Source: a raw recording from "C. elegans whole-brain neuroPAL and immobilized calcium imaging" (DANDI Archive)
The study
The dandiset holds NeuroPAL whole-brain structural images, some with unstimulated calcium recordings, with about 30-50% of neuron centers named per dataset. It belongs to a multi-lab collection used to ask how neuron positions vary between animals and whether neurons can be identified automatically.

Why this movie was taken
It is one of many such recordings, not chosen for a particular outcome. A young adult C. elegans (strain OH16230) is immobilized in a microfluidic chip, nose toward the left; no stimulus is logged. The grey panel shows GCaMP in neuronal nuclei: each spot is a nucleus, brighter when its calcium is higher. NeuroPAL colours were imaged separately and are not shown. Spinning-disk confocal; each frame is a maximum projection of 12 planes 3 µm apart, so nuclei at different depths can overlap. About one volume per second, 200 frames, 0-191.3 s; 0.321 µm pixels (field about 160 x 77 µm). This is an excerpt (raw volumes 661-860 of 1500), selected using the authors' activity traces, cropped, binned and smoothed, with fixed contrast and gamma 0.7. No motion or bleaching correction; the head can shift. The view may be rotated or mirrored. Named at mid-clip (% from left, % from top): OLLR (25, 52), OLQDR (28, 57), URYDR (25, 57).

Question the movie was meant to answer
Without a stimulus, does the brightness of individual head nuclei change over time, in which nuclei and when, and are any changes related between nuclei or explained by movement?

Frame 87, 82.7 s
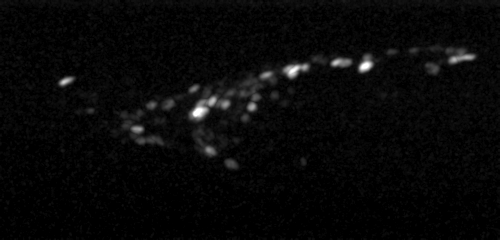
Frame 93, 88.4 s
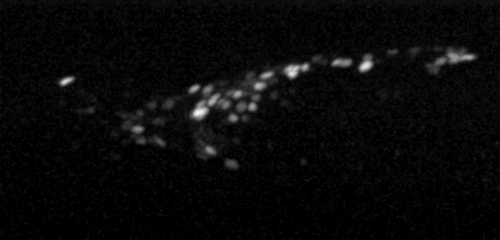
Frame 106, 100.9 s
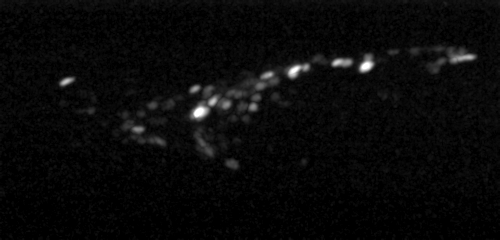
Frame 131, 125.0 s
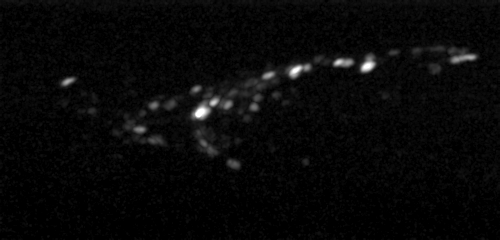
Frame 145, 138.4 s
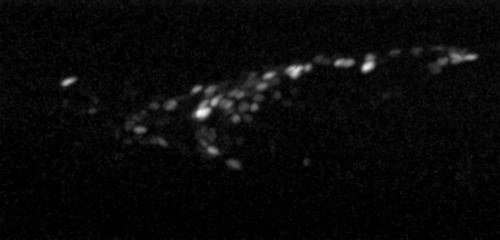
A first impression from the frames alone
Three successive dorsal-neuron peaks each coincide with a deeper failure of the trio's plateau. Seen: in the trio state the rounder dorsal neuron peaks near 67 s, is raised at about 81-92 s, and is raised again at about 130-142 s. The retrovesicular and cord trio members sag by about a fifth at 68-70 s with no ensemble recruitment. In the second episode the trio dims (about 40% in the cord member), the ensemble appears and then collapses. In the third the trio falls to rest. The notes treat the dorsal rhythm as a separate schedule, but these three coincidences suggest that it opens windows in which the state can end, with the outcome depending on how weak the trio already is. Known: in other worms SMD-type head neurons are active around reversal-to-turn transitions. Inference: the rhythm gates the switch. Three events cannot exclude chance, and a common input could drive both.

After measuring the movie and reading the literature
Head-neuron pulses accompany dips in a brain state
In one held-still worm, all three pulses of one head nerve cell within a presumed "go backward" brain state came with a weakening of that state (a small sag, a deep dip, then a full exit), which fits published work on SMD neurons but does not show that the pulse causes the weakening.

Two tests that the gating claim needs could not be run: silencing the dorsal cell, and naming it. A third, whether it leads, gave a mixed answer. What remains is an association.

The worm switches between two opposed brain-wide states. Three nuclei (front of the dense ganglia, retrovesicular, cord) switch on near 35 s and leave after 135 s, while a large ensemble does the opposite. The front nucleus sits where AVA, the main reverse-command neuron, is named in a sister movie, so the trio is presumed to be the reverse state.

The observation holds. In 3 of 3 pulses within that state (62.5-70.2, 76.9-91.3, 129.8-142.3 s) the trio weakens: cord by 20%, then 38%, then a full exit; the ensemble is silent, then transient, then takes over. The association survives correction for choosing among 47 traces (p=0.011, the test's floor) and does not depend on ROI size.

The raw data's treatment is unlikely to have produced it. Maximum projection can mix depths, but neighbouring nuclei do not share the sag, with one exception (-19%). Fixed contrast clips the trio's plateau, which hides small sags and does not create them. Averaging is per plane, not over time. The excerpt was picked for large shared changes, so such events are over-represented and their rate cannot be inferred.

Evidence on order conflicts. The fastest cord fall follows the fastest dorsal rise by 3.8, 5.8 and 4.8 s, yet the trio was already declining before 2 of 3 pulses. In rec_16013643, nuclei at named SMDVL, SMDVR and RIVL positions rise at 3 of 3 AVA failures, but simultaneously with the AVA fall to within about a second. In the other two movies unnamed cells chosen after the fact precede dips in only 2 of 4 and 1 of 3 peaks. The dorsal cell also pulses twice outside the state. A shared input, or release of the cell as the state weakens, fits as well as gating.

"The weaker the trio, the worse the outcome" is not supported: the trio had recovered fully before the second, deeper dip.

The nearest paper I opened, Kaplan et al. (PMC7014571), already reports SMD peaks at reverse-state termination in immobilised worms, and longer reverse states when SMDs are silenced. PMC11326294 agrees in moving worms. What may be new is one event: a pulse with a reversible sag and no forward recruitment near 68 s. The source paper could not be opened.

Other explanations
1. Common input, or the falling command state itself, releases the dorsal cell, which reports the attempt and does not gate it. For: the trio declines before 2 of 3 pulses; no lead in rec_16013643; (170,103) pulses with the dorsal cell and two anterior cells sag with the trio; Kaplan et al. report that AIB holds SMD in its low-activity state. Against: fastest falls follow fastest rises, and published SMD silencing lengthens reversals. About 50% as the main cause here; compatible with SMD identity.

2. Independent rhythm coinciding by chance. For: pulses in both states, three events, smooth traces; unnamed cells in other movies coincide in only 2 of 4 and 1 of 3. Against: corrected p=0.011 and rec_16013643. About 12%.

3. Motion, focus or overlap. Against: shifts up to 0.6 px, flanks show the sag, ROI size does not matter, several nuclei do not sag. For: depth motion cannot be seen and one unrelated nucleus fell 19%. About 4%.

4. "Outcome depends on how weak the trio already is": not supported. The cord was as strong before the second, deeper dip (70.8) as before the first (70.5), slightly weaker before the third (67.4). Pulse width (5.8, 10.6, 11.5 s) does not separate the second from the third.

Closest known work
Nearest: PMC7014571 (Kaplan et al. 2020), opened. Same: in immobilised worms, mutually exclusive SMDD/V peaks coincide with termination of the reverse command state (their Fig. S5K); silencing SMDs lengthens that state (Fig. 5K); they conclude SMDs promote termination. Different: named cells, many animals, perturbation. Left as new: only a partial, reversible sag with an isolated pulse, 1 event of 3 here, not described in the passages I read.

PMC11326294 (preprint), opened. Same: silencing SMD, SAA or SMB lengthens reversals; SMD and SAA peak near reversal ends; SMDV and RIV are active in turns. Different: moving animals in odour gradients.

PMC13246447 (journal version), opened at keywords only: turn-sequence neurons terminate reversals.

PMC13661047, opened at keywords only: SMDV, SMDD, AVA and RME clusters in restrained worms; termination not tested in the passages read.

Seen only as search results, not opened: PMC6624016, PMC8570696, PMC7862714.

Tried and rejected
Patch correlation failed on a function argument; centroid tracking replaced it. The tracker slipped from the cord and front nuclei when they dimmed, so only nose, (232,164) and (303,162) set the drift. Saturated cores were rejected for small sags; flanks were used. "Depth follows prior weakness" was not supported. Pulse width as the deciding factor is unresolved with three events. My own earlier reading, that the dorsal cell clearly precedes the trio, was narrowed after the pre-pulse slopes and the simultaneous onsets in rec_16013643. The 114.4 s ensemble onset came from a threshold too near baseline and was discarded; the half-rise is 125.9 s. The peak finder in a check misses exits at the edge of a state, so its count for rec_16013643 (1 dip) covers only the partial event.

